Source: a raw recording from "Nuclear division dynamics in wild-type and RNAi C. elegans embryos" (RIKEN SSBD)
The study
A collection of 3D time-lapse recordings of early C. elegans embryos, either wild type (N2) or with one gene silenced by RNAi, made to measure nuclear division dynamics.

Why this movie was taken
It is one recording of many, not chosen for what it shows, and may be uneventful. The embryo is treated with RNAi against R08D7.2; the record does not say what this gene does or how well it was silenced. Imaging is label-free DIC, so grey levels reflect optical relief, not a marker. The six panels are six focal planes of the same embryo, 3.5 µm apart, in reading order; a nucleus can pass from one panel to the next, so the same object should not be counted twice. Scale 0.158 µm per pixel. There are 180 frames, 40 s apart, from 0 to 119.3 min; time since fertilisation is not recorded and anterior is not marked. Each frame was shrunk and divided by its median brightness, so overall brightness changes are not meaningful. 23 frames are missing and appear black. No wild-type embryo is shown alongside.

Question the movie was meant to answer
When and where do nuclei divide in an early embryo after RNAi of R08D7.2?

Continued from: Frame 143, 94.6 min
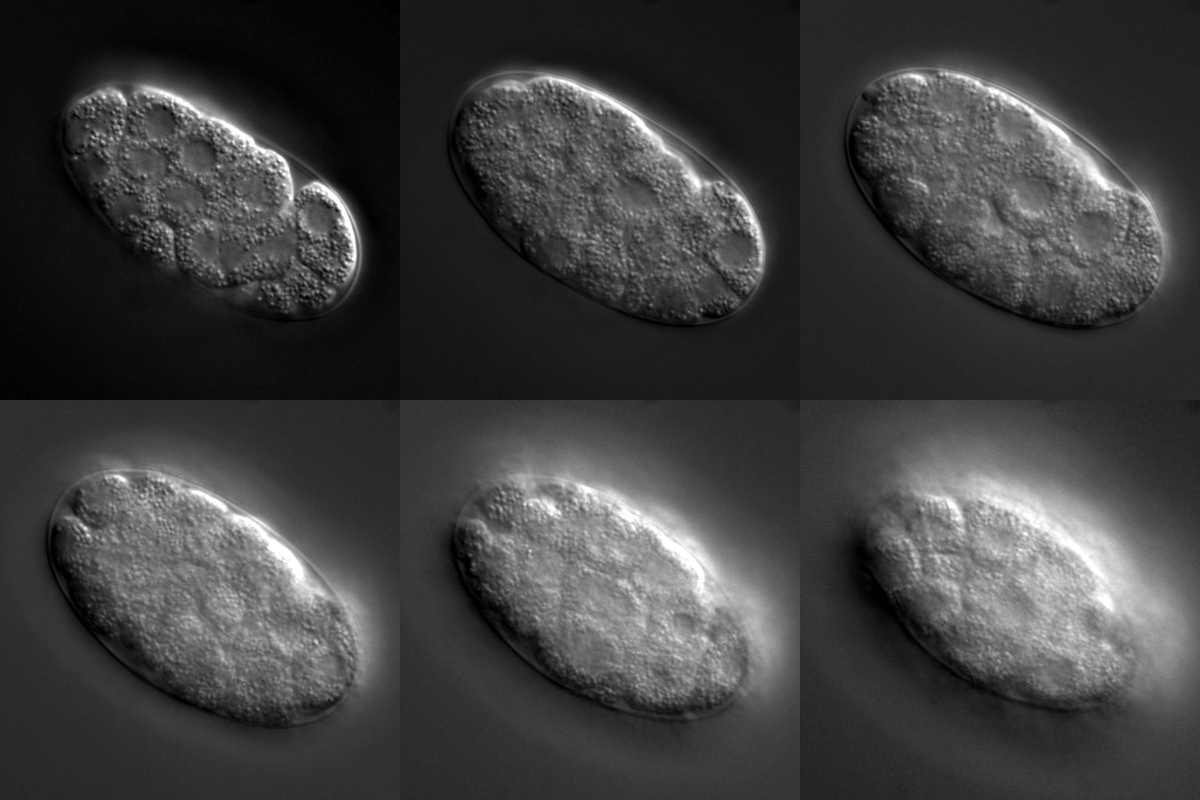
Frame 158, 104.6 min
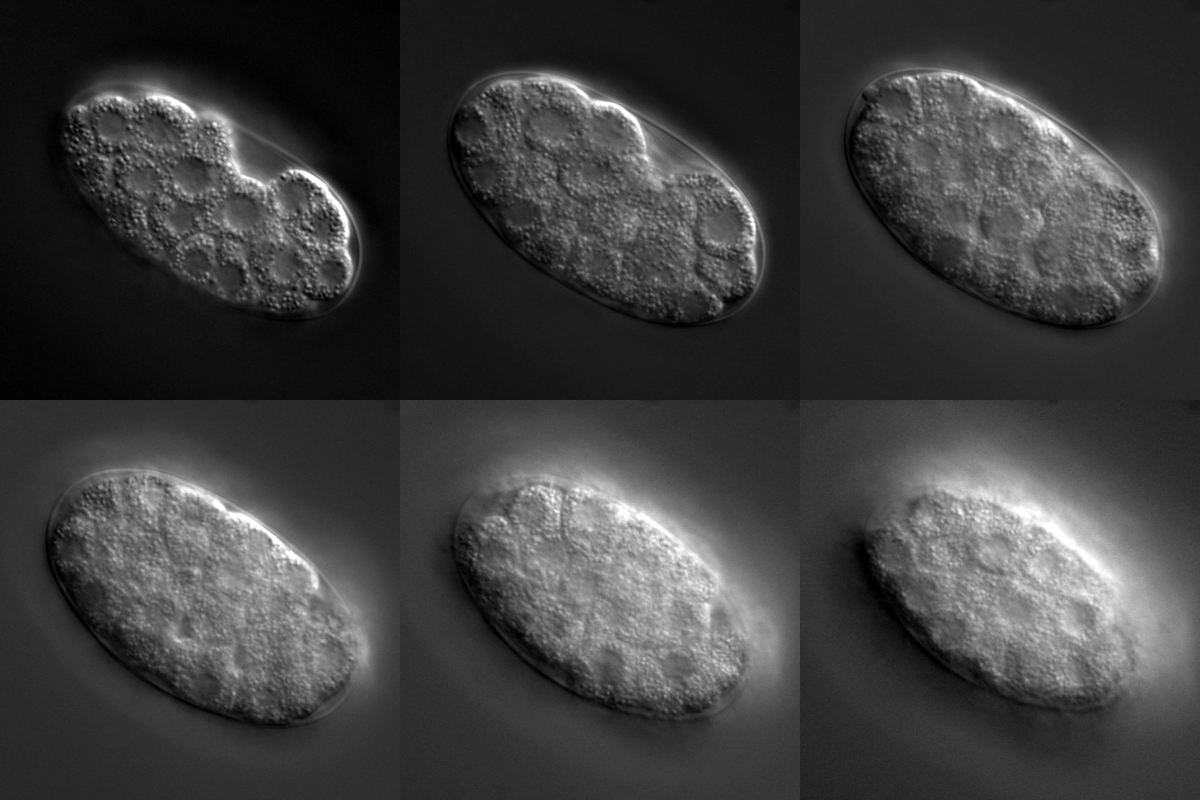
The AB descendants have finished their division, taking the embryo to probably the mid-40s in cells, and have returned to interphase. Small nuclei already appear among the shallow cells by 98.0 min. They become well rounded by 100.0-101.3, and by 104.6 many evenly spaced nuclei fill the shallow planes, with others recognisable in the deepest. I cannot count all the deep ones.

The E daughters now appear to divide in the interior. The anterior nucleus, presumed Ea, is still compact at 100.0 min, lengthens across the embryo at 100.6-101.3 and leaves a small, compact nucleus by 102.6. The more posterior one, Ep, stays large until about 103.3 and is reduced to a diffuse strip by 104.6. Mitosis thus comes about 45 min after E's, Ea slightly first, although the furrows are not seen.

The posterior cleft meanwhile opens into a broad hollow along the probable ventral flank, mostly from 100.0 min, as the cells in front of it round and draw back from the shell. In wild type, MS, AB, D and P4 descendants extend over Ea and Ep, and dividing AB cells retract these extensions (PMC3583717), so gastrulation interrupted by mitosis could open it; simple cell shifting remains possible. Large nuclei in posterior cells remain intact, so those lineages still cycle more slowly than AB.

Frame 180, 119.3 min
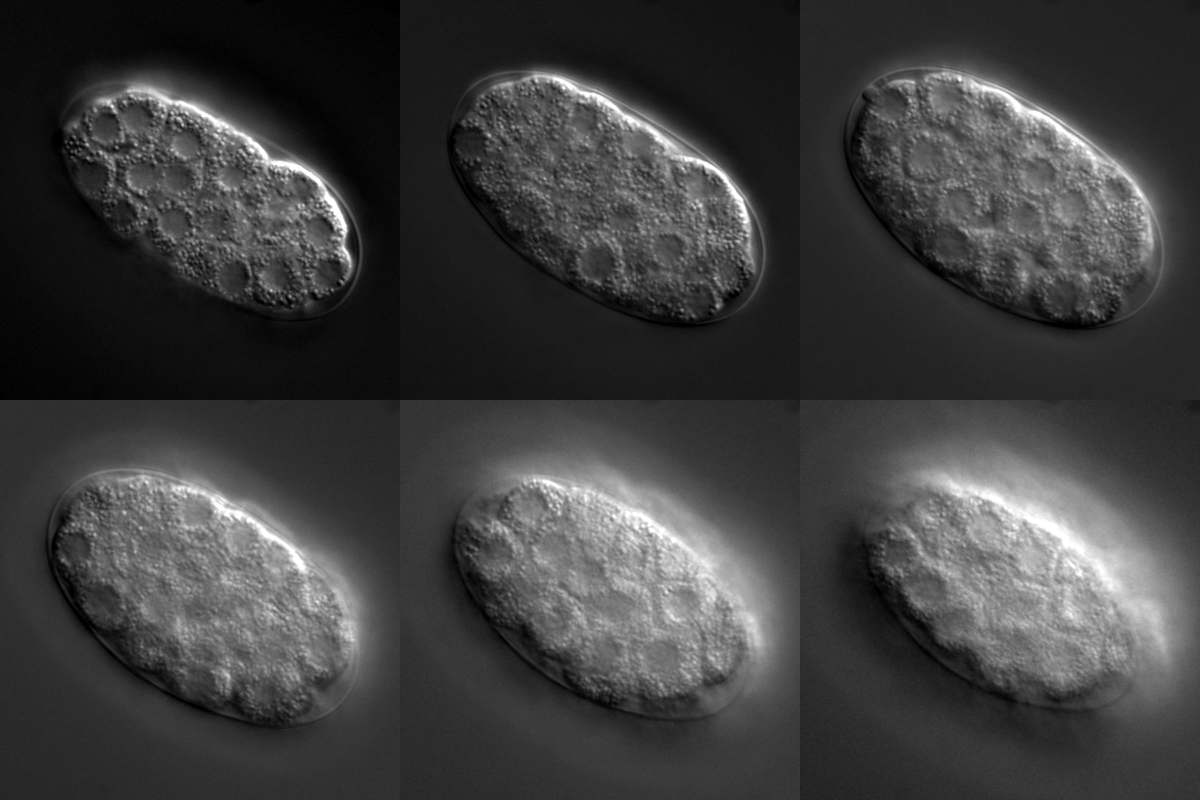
The embryo has closed the hollow on its probable ventral flank while MS descendants and posterior cells divided. At 104.6 min large nuclei lie in front of the hollow. By 112.0 they have given way to smaller nuclei beneath a scalloped edge, probably MS's granddaughters dividing about 30 min after the previous MS round. A large nucleus in the posterior cell, probably D, becomes a longer clear zone by 107.3 min and is then lost, suggesting division there too.

The hollow narrows to a notch by 112.0 min and is nearly flat by 119.3, as cells in front move several micrometres posteriorly. This could be the last step of covering the E lineage by MS descendants, but Ea and Ep had already entered mitosis in the interior, so spreading of the newly divided MS cells, or a later ingression, could equally fill the gap. Interior nuclei become clear where Ea and Ep broke down; by about 113 min four lie there, probably their daughters, though I did not see the furrows.

Shallow AB nuclei stay intact, fitting their lengthening cycle. Across the recording, the order and placement of divisions reveal no obvious R08D7.2 defect, though mild delays or weak silencing remain possible.

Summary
The embryo partitions one cell into lineages that each keep their own division clock, using polarity, spindle positioning and contractile cortex. A pseudocleaving zygote joined its pronuclei by 1.3 min, lost their outlines between 4.0 and 6.7, and had divided unequally into AB and P1 by 9.3. AB broke down its nucleus at about 19-20 min, and P1 followed roughly 2 min later, giving four cells by 26.0. ABa and ABp entered mitosis at 33-34 min, EMS at 37-39 and P2 at 41-43. The AB descendants divided again from about 48, 66 and 90-94 min, in near-synchronous waves that became more widely spaced. MS and E entered mitosis by 56.7 min, C divided by 62.6, and P3 last, at 68-70. MS's daughters divided around 80 min and its granddaughters probably by 112. The presumed E daughters sank a few micrometres from about 80 to 97 min and entered mitosis inside the embryo at 101-105. From 100 min a hollow opened on the probable ventral flank; it closed by 119.3, leaving many small interphase nuclei.

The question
The movie answers this clearly to about twelve cells and partly afterwards. Loss and return of granule-free nuclei time each division: zygote 4.0-14.0 min, AB then P1 18.7-26.0, ABa/ABp 32.7-37.3, EMS 37.3-42.0, P2 41.3-46.0 (its furrow was unseen), the AB granddaughters 48.0-53.3, and P3 66.6-71. Divisions ran along the long axis in the zygote, P1 and EMS, obliquely across it in AB, and in depth with a skew in ABa/ABp. Later AB and MS rounds are visible, but deep nuclei, missing frames and the roll prevent full counts; for E's daughters only nuclear loss and return were seen. I saw no obvious R08D7.2 defect: the AB-P1 lag of about 2 min and the AB intervals match a wild-type recording of the same collection to within a minute or two. With so few embryos and no evidence of silencing, mild effects cannot be excluded.

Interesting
1. The zygote pinched so deeply at 0.0 min that it resembled two cells, yet relaxed by 1.3. This could reflect strong cortical contractility, or ordinary variation. I am confident of the event but unsure it is abnormal. Furrow depth could be compared across matched wild-type and RNAi embryos, with labelled NMY-2 and membrane.

2. The AB cycle lengthened from about 14-15 min to 17-18 and then 25, while nuclei shrank from roughly 8 µm at 29.3 min to about 4 µm by 119.3. A wild-type recording gives about 14, 15, 17 and 24 min, so the trend is not an RNAi effect. Falling CDC-25 or a rising nucleus-to-cytoplasm ratio could slow the clock; in other work AB cycle time scales with cell volume (PMC4309120). I am confident of the trend, not its cause. Histone-tagged lineages with altered cell volume or CDC-25 dose would test it.

3. The probable ventral hollow opened at about 100 min, after AB mitosis, and closed by 119.3, while MS descendants probably divided nearby. Because Ea and Ep had already sunk and entered mitosis by 105, closure may be final covering by neighbours, division-driven spreading, or a later ingression. I am moderately confident that gastrulation contributes. E-lineage and membrane markers would show which cells enter; blocking ingression or delaying MS division would separate the causes.

